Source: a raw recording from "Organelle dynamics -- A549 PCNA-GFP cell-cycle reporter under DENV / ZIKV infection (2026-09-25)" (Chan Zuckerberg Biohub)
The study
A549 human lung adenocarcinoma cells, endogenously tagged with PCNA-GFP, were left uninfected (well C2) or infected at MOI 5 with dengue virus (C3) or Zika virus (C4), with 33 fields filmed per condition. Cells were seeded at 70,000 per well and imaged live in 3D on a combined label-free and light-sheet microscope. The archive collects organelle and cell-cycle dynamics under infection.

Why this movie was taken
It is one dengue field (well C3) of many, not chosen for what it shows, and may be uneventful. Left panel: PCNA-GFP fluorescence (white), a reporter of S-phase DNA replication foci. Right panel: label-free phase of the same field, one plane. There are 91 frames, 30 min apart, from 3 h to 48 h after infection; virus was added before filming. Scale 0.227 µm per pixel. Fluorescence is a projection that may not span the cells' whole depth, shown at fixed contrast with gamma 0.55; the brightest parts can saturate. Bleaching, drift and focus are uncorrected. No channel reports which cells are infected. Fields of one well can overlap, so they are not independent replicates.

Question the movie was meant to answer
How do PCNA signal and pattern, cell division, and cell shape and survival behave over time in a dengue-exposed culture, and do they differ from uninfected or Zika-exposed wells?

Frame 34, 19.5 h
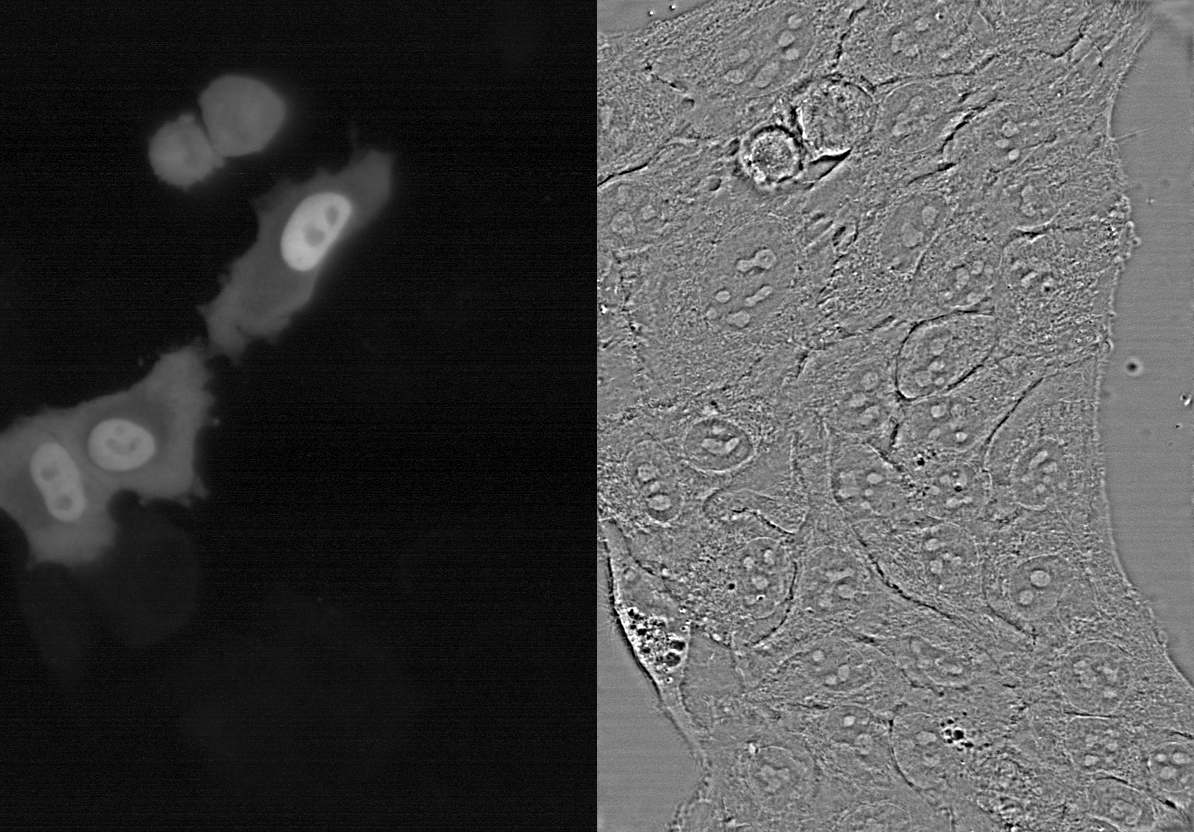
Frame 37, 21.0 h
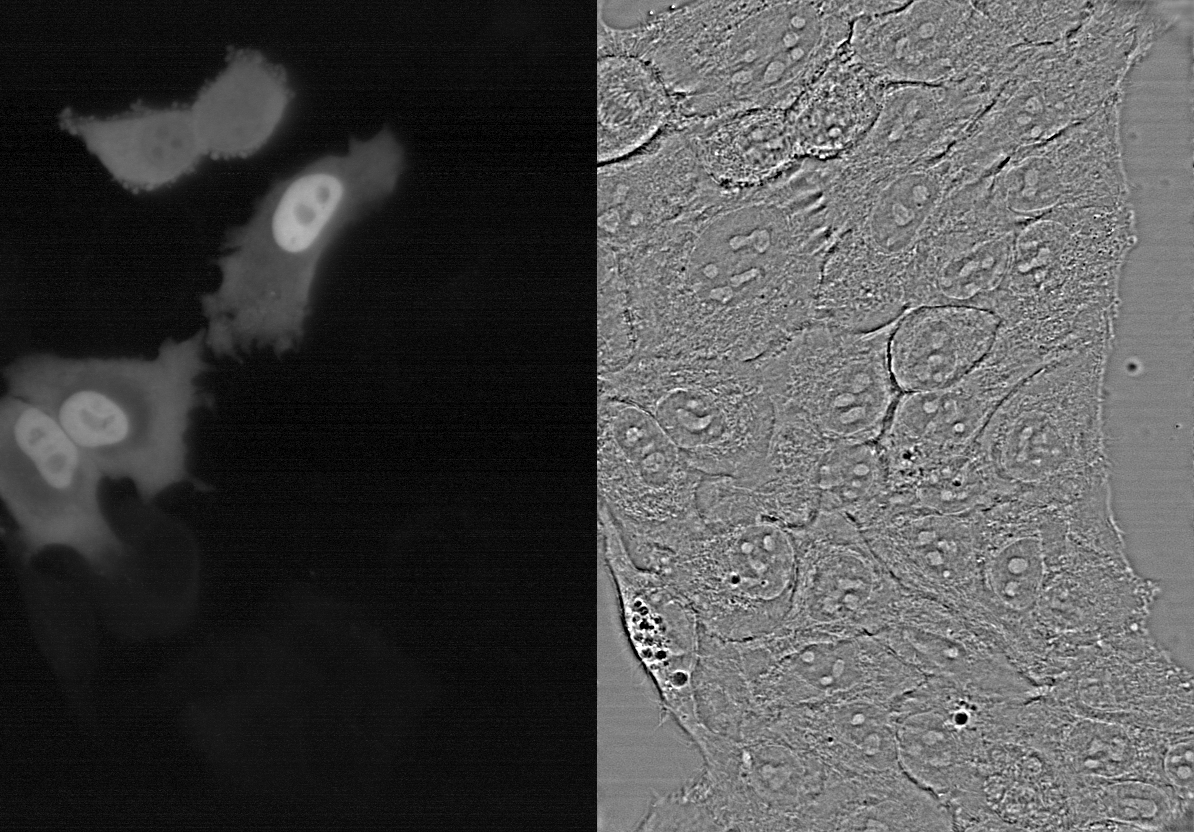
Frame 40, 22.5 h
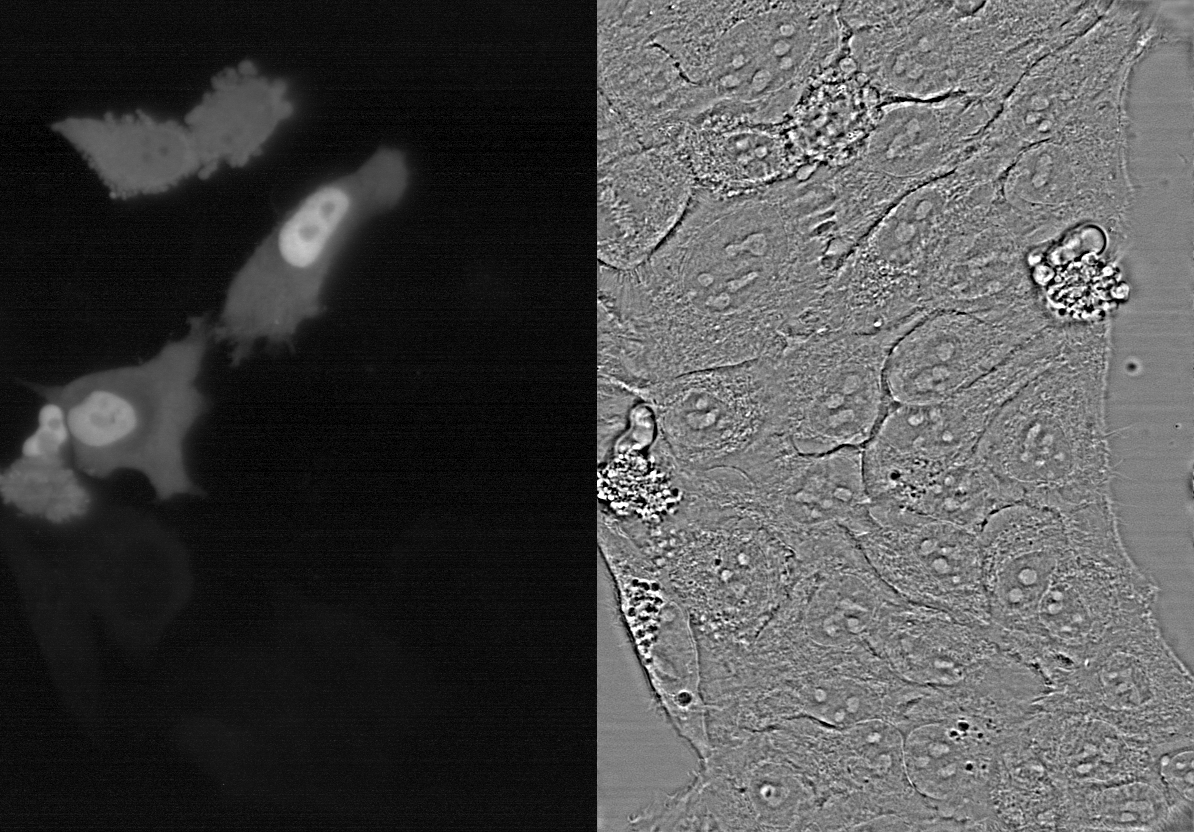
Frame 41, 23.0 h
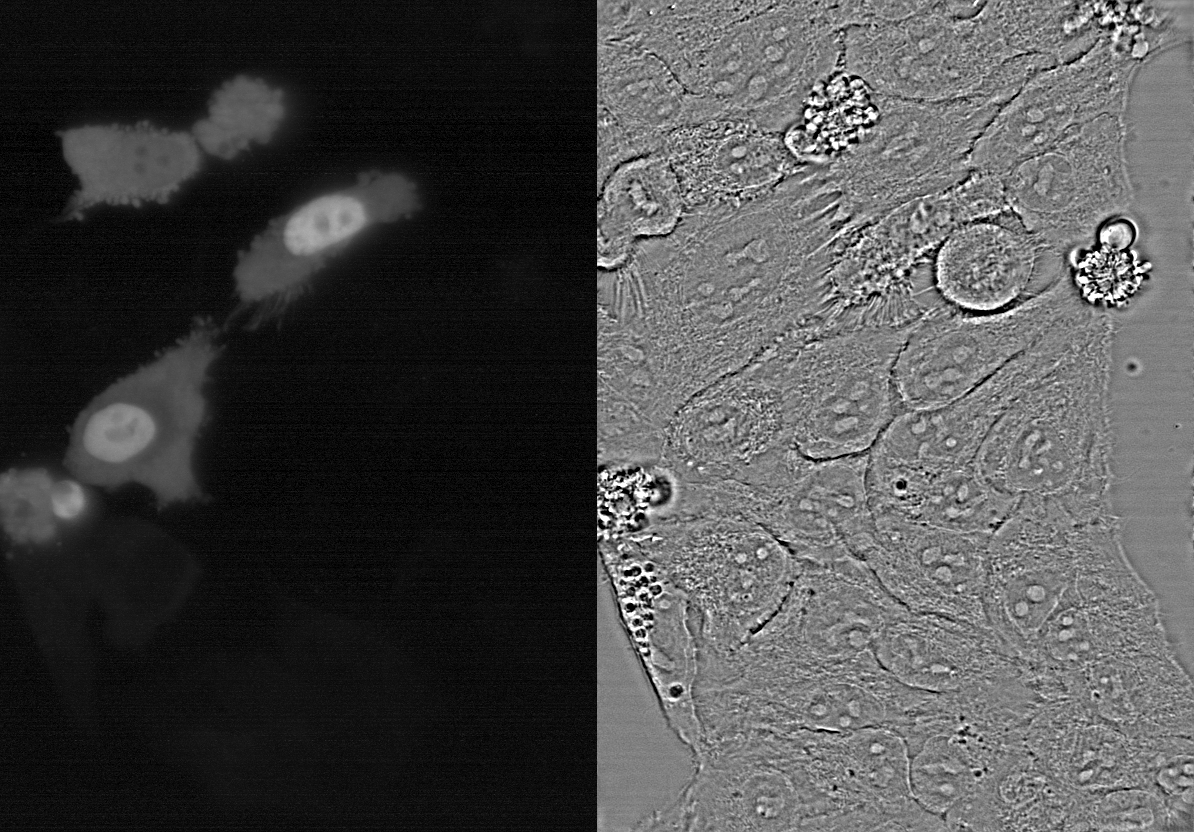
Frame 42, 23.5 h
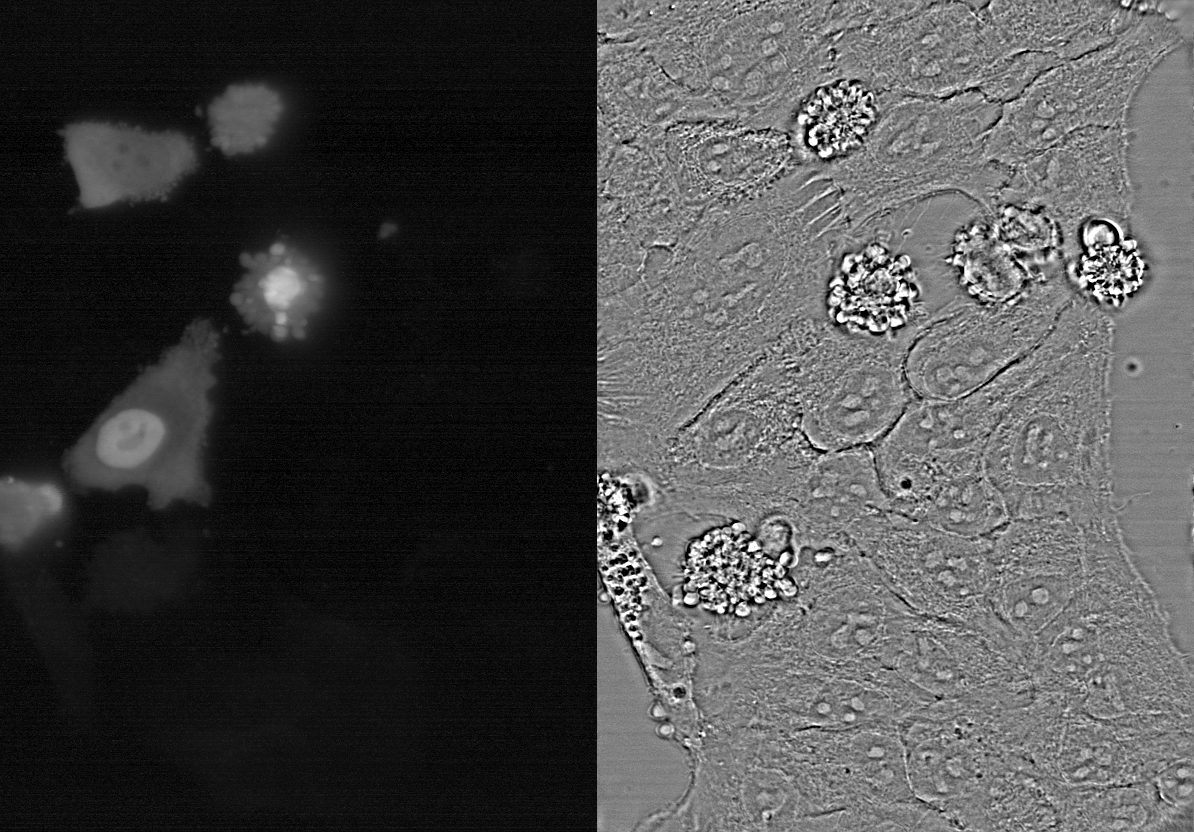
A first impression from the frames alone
Post-mitotic nuclei that never re-concentrate PCNA, although nucleoli return. Seen: both daughters flatten and show dark nucleoli from about 20.5 h, but nuclear PCNA never exceeds cytoplasmic PCNA, for about 13 h in the survivor. The earlier pair, born at 14.5 h, enriched nuclear PCNA within 1-2.5 h. The middle cell and the G1 sister kept bright nuclei at the same clock time, so nuclei already built held their PCNA and only the nuclei rebuilt after 19 h failed. Established: PCNA is a trimer, too large when tagged to cross nuclear pores freely, so it normally needs import after division. Inference: a sealed nucleus without import should look clearly darker than the cytoplasm, so a near-equal signal hints at a leaky or incompletely sealed envelope, although cytoplasm above and below the nucleus in the projection could mask a dark nucleus. Nuclear reassembly may be a vulnerable step in a stressed or infected cell. This is one lineage with unknown infection status.

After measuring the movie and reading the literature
A daughter nucleus that never visibly refilled with PCNA
In 1 of 16 daughter cells measured for at least about five hours after division, in a dengue-exposed culture, the new nucleus had nucleoli but showed no clear build-up of the replication protein PCNA during the 13 hours before the cell died; the cause, and whether that cell was infected, are unknown.

Two things limit this result from the start. Only a projection is supplied, so nuclear PCNA cannot be read in single planes, and nothing shows which cells are infected. The mechanism is therefore untested.

When a cell divides, PCNA spills through the whole cell, and each daughter normally pulls it back into its new nucleus. In this dengue-exposed field one daughter, born at about 19.5 h, did not clearly do so. It formed a round nucleus with nucleoli in phase and lived to about 33 h. Its nuclear-to-cytoplasmic ratio was 0.9-1.14 for 8 h and at most 1.28 later, so 'never exceeds' is too strong and 'never clearly exceeds' is right. Its sister was flat too, but died too early to judge.

I measured 17 daughters in six movies. Of 16 followed to about 5 h or more, 14 reached 1.7 or higher. The exceptions were this cell and one uninfected daughter at 1.3, which looks enriched and whose large nucleus spoils the ratio. Of nine followed for 10 h or more, this cell alone never passed 1.3. Counter-evidence: an uninfected daughter in a crowded, striped area was equally flat (1.10, 0.95) at 5-7 h, then recovered to 1.6-2.0. So flatness in the first hours is not special; only its persistence is, in one cell.

Could the projection produce it? A modest enrichment could be hidden in this compact cell. A three-fold one, as in the earlier pair of the same movie, could hardly be. The darkness of nucleoli against nucleoplasm did not increase with time, as it did in the earlier pair, but the noise control for that test failed.

The wider claim, that existing nuclei hold PCNA and only rebuilt ones fail, is contradicted. In another dengue field an interphase nucleus with herniations fell from 3.3 to 1.4 in an hour, refilled, and fell again, which looks like rupture and repair. A pair born there at about 21.5 h refilled by eye. Two of three Zika daughters enriched and later lost PCNA. No other movie opened shows failure lasting from birth.

The safest reading is a sick cell, blebbing from early on and then dying, whose import or retention of PCNA was poor. Leak and weak import cannot be told apart. The nearest paper opened shows that removing Nup62 during mitosis impairs import into daughters, but their nuclei are small and this one looks normal by eye. Dengue and Zika are reported to alter nucleoporins, so a viral cause is possible but unsupported here: 4 of 4 other measured daughters in the dengue well imported. What remains new is a single unexplained case.

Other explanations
1. Projection or local optics hiding a real, modest enrichment: about 20%. For: D1 is compact (about 450-600 µm² against 720-910 for E2); the projection may not span the cell; the control in C_2_0027 changed about two-fold in brightness between frames 69 and 74 and looked flat in a striped area. Against: nucleoli are visible, so the nucleus lies at least partly within the projection; D1's brightness is steady; an E2-like 3-fold ratio could hardly hide. No bright nucleus remains near D1 after 23 h, so E2, about 65 µm away, is the only optical control afterwards.
2. Normal but slow or quiescent G1: about 10%. For: the flat control to +6.8 h, and UN0151_a reading 1.30 at +10.8 h (large nucleus, ring partly inside). Against: the C_2_0027 control reached 1.6-2.0 by +9 to +12 h; D1 did not.
3. Nuclear rupture without repair: about 10%. For: rupture-and-refill-like loss in another cell of the well. Against: no hernia and no moment of loss in D1.
4. Different reporter behaviour in this cell: about 10%. Against: its mother had a bright nucleus and S-phase foci.
Possible causes inside the best explanation, not added to it: a death programme degrading the barrier (for: blebbing, both sisters died; against: 13 h is long), or viral protease cutting nucleoporins (for: PMC7354628; against: infection unknown, 4 of 4 other measured daughters in the dengue well imported).
Excluded: field-wide bleaching or defocus (E2 steady) and repeated frames.

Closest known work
Nearest opened: PMC13561880, where losing Nup62 during mitosis impairs import into daughter nuclei and leaves them small. Same: post-mitotic import failure. Differs: engineered depletion, no virus; D1's nucleus is not obviously small.
PMC7354628 (opened): DENV and ZIKV alter Nup62, Nup98, Nup153 or TPR and envelope integrity in Huh-7 through NS2B3. Differs: fixed cells and blots; no daughters or PCNA in the passages read, and transport effects are left to further study.
PMC13761373 (opened): nuclear blebs precede repeated ruptures (NLS-GFP). It matches the C_3_0128 cell, not D1.
PMC5464964 (opened): endogenous PCNA spreads at envelope breakdown, stays low 8-10 h after mitosis, and is lost in quiescence.
PMC11123513 and PMC9093132: abstracts only.
Left as new: one unexplained daughter in a dengue-exposed well with flat PCNA for 13 h. The kind of defect is known; its link to infection is not shown.

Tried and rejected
Cytoplasmic dips as noise control for the nucleolar dip: failed (0.1-0.6, discs hit blebs and edges), so the dip test is supportive only. Total PCNA per cell: touching cells merged in the mask, so only D1 after frame 42 is usable (about 1,050-1,420 units, no clear trend). Clock-time rule (nuclei built after 19 h fail): rejected by the pair born at about 21.5 h in C_3_0128. C_2_0027 daughter as a second failure: rejected, it recovers. Zika daughters as the same event: rejected, they enrich first. Fixed-radius ring: understates N/C in very large nuclei (UN0151_a, UN0151_b). Hand-placed centres were checked by overlay, not by a second observer. Nuclear size was not segmented. C_3_0139 and C_3_0001 were not opened.

